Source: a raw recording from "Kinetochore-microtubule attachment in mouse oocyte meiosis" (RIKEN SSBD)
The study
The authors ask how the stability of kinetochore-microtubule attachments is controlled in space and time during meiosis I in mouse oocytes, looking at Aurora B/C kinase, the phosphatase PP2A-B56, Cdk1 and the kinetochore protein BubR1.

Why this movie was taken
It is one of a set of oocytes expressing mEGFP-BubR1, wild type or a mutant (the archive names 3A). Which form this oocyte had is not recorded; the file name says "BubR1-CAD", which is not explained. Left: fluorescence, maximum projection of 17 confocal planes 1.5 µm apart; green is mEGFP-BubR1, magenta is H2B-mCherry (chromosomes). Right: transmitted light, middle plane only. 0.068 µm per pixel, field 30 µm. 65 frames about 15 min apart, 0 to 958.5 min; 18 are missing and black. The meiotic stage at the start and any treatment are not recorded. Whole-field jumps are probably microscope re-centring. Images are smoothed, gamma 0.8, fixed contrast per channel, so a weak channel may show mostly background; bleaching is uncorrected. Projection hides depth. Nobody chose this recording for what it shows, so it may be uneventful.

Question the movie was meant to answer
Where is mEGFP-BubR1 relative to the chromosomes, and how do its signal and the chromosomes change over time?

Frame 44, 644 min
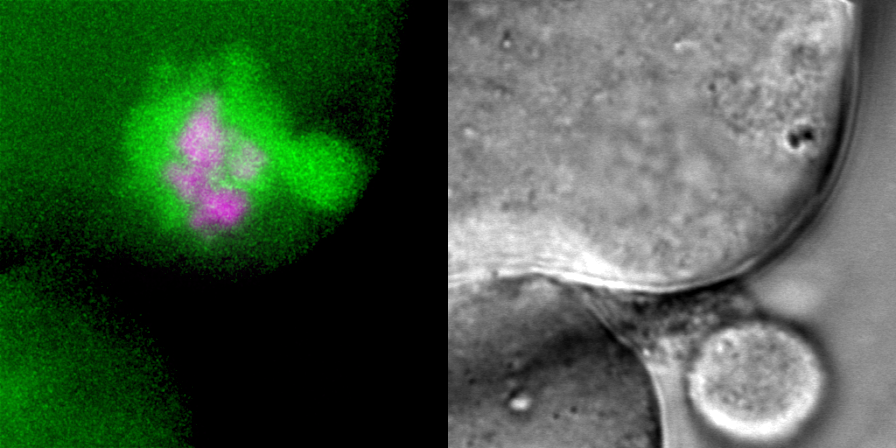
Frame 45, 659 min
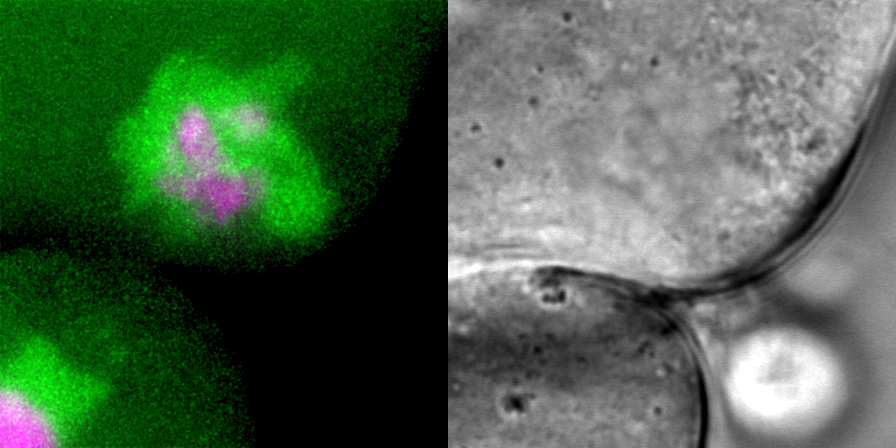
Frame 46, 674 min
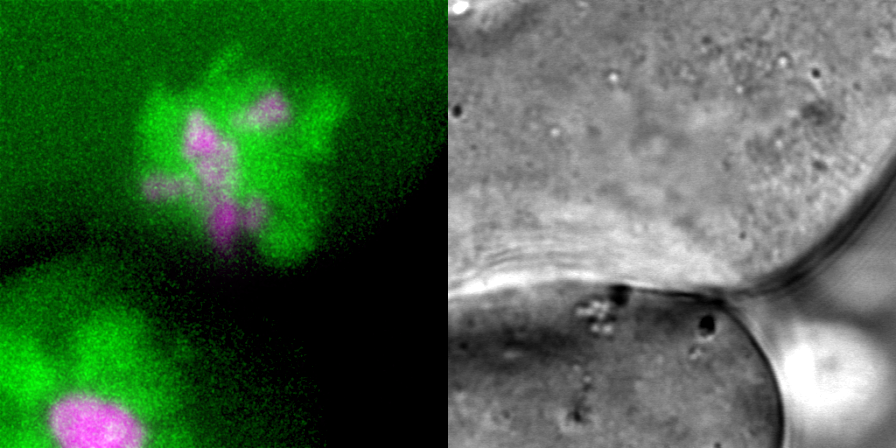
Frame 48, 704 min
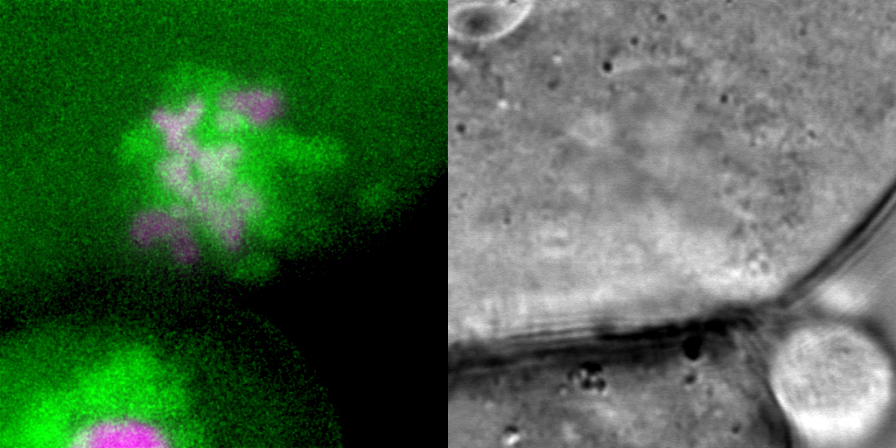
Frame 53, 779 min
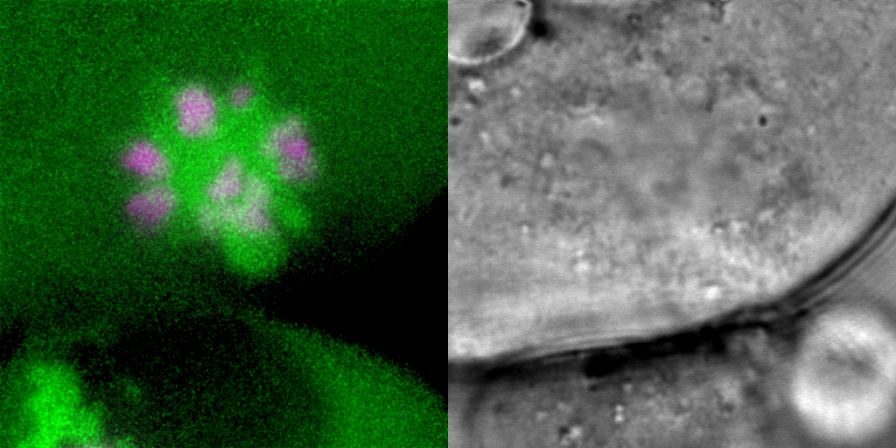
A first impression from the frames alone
Chromosomes reopen as a few lasting clumps rather than about 20 separate dyads. Frames: the compact mass opens at 644 min, but by 764 min it has become about five outer bodies, mostly 2.5-3 µm wide, plus a lobed cluster. A similar rosette is recognisable to 869-929 min, shifting in small steps and drawing closer. At 494 min about 25 small bodies had been resolvable, so resolution alone does not explain the clumps. Inference: dyads may have stuck together during telophase bunching and failed to individualise, so that groups move as units. That could be a cause of the missing meiosis II plate as well as a result of a poor spindle. Established: in mitotic cells, changes at chromosome surfaces control clustering at exit and separation at the next entry.

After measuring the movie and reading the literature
Egg chromosomes come apart only as clumps
In one of four filmed mouse eggs, the chromosomes opened after the first division into about four to ten touching groups instead of about twenty separate chromosomes, but the groups exchanged pieces, this egg's first division was already abnormal, and the cause was not tested.

The tests that could decide the cause could not be run: there are no z-stacks, kinetochore counts per group, microtubule marker or microtubule removal. What follows is one oocyte of four.

After meiosis I a mouse oocyte's chromosomes bunch briefly, individualise and line up for meiosis II. Published imaging gives 40 ± 7 min for the bunched stage (PMC6680117). Here the mass stays single in every readable frame for at least 90 min, or 120 min by a looser criterion, but L23 also took about 75 min. The mass is not reliably tighter than in the others: the small area comes from one partly saturated frame.

The re-opening is unusual. At 494 min about 21 bodies are resolved; from 764 min there are 4-10. Could projection alone do this? Twenty simulated separate dyads, projected and counted the same way, gave 11-18 bodies, and blurring frame 34 heavily still left 13. So separate, non-touching dyads are unlikely, but touching individual ones are not excluded. Two measurements weaken the contrast. A second counting method gives 23 at frames 52-53, the same as L23. At strict thresholds L21, probably seen edge-on, is as merged as this oocyte. L6 is the clearest contrast.

The groups are not lasting units. One splits at 794 min and part of it moves against another; a slim body leaves the top group later; a pair that seemed merged shows a seam. Sticking strong enough to hold fixed groups is therefore not supported; weak adhesion is possible.

Nor is it shown that clumping prevents the plate. This oocyte was different hours earlier: its bivalents sat around a near-round green domain, with 2-18% of H2B in the inner half against 20-52% in the other three. Detected BubR1 puncta peaked at 8, against 29-39, although its bright green background may hide some. Trouble in meiosis I carried into meiosis II fits best, but this is inference. The green domain's blunt shape just after re-opening is shared with L23 and does not help. General ill health remains possible.

The nearest known case is Ndc80-deleted oocytes, which pass from a non-bipolar first spindle to massive misalignment in meiosis II (PMC7253481). Ki-67 sticking is known from mitotic cells (PMC8786303). What is left as new is the clumped form of re-opening in a single oocyte, its BubR1 form unrecorded. The source paper's full text was unavailable, and its abstract does not address this stage.

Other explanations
A. Surface sticking that itself prevents the plate (about 15%). For: groups persist over about 3 h. Against: seams, splitting and exchange; free small bodies in many frames. No surface marker, and no nocodazole test.
B. Projection overlap (about 20%). For: no z data; L21 merges as much at strict thresholds; LoG counts overlap L23. Against: simulated separate dyads give 11-18, main 4-10. Touching but individual dyads are not excluded.
C. Ill health or photodamage (about 15%). For: 1 of 4, abnormal from meiosis I; projected H2B falls from about 1018 to 816 units while it rises in the other three. Against: it separated its chromosomes and partly dispersed them.
D. Effect of the BubR1 form: cannot be assigned, because the condition is unrecorded; it could underlie the best explanation.

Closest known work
Nearest: PMC7253481 (opened in part): Ndc80-deleted oocytes with non-bipolar meiosis I spindles, aberrant anaphase I, then massive misalignment in meiosis II. Same: bad meiosis I followed by no proper plate. Differs: 38 of 56 made bipolar-shaped meiosis II spindles; lasting clumps not described in the passages read. Left as new: only the clumped form of re-opening, in one oocyte.
PMC6680117 (opened in part): normal oocytes, interkinesis 40 ± 7 min, then individualisation and congression in 70 ± 20 min. Same transition and marker; differs in being complete.
PMC12457643 (opened in part): Kif11-haploinsufficient oocytes, perturbed elongation of the meiosis I spindle; passages read concern meiosis I.
PMC8786303 (opened in part): Ki-67-depleted mitotic chromosomes stick in one mass that impairs spindle assembly. Same idea; no oocyte case in the passages read.
PMC12214816 (opened in part): BUBR1-3A overexpression in oocytes; no clumping in the passages read.
PMC9151767 (opening only): rRNA and Ki-67 in mitotic chromosome clustering.

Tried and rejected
Defocus or blur as the whole cause: frame 34 blurred by 4 px still gives 13 bodies. Projection of fully separate dyads as the whole cause: simulation gives 11-18. Saturation: red-saturated pixels in frames 45, 46 and 54 (214-324) coincide with the bright mass in the lower cell; frame 37 has 776, so its small area is not relied on. LoG counts over-split bivalents (46 at frame 28), so valley counts were preferred, but the LoG result is reported because it weakens the contrast. Circle fits to the lower cell were unstable; whether it is a large polar body or a neighbour is open. Green-domain shape failed in some L6 and L21 frames. Dyads per group cannot be counted from a projection.
Withdrawn from the first version: that the mass is robustly tighter here, that small bodies stay separate throughout, and that a blunt green domain after 644 min sets this oocyte apart.

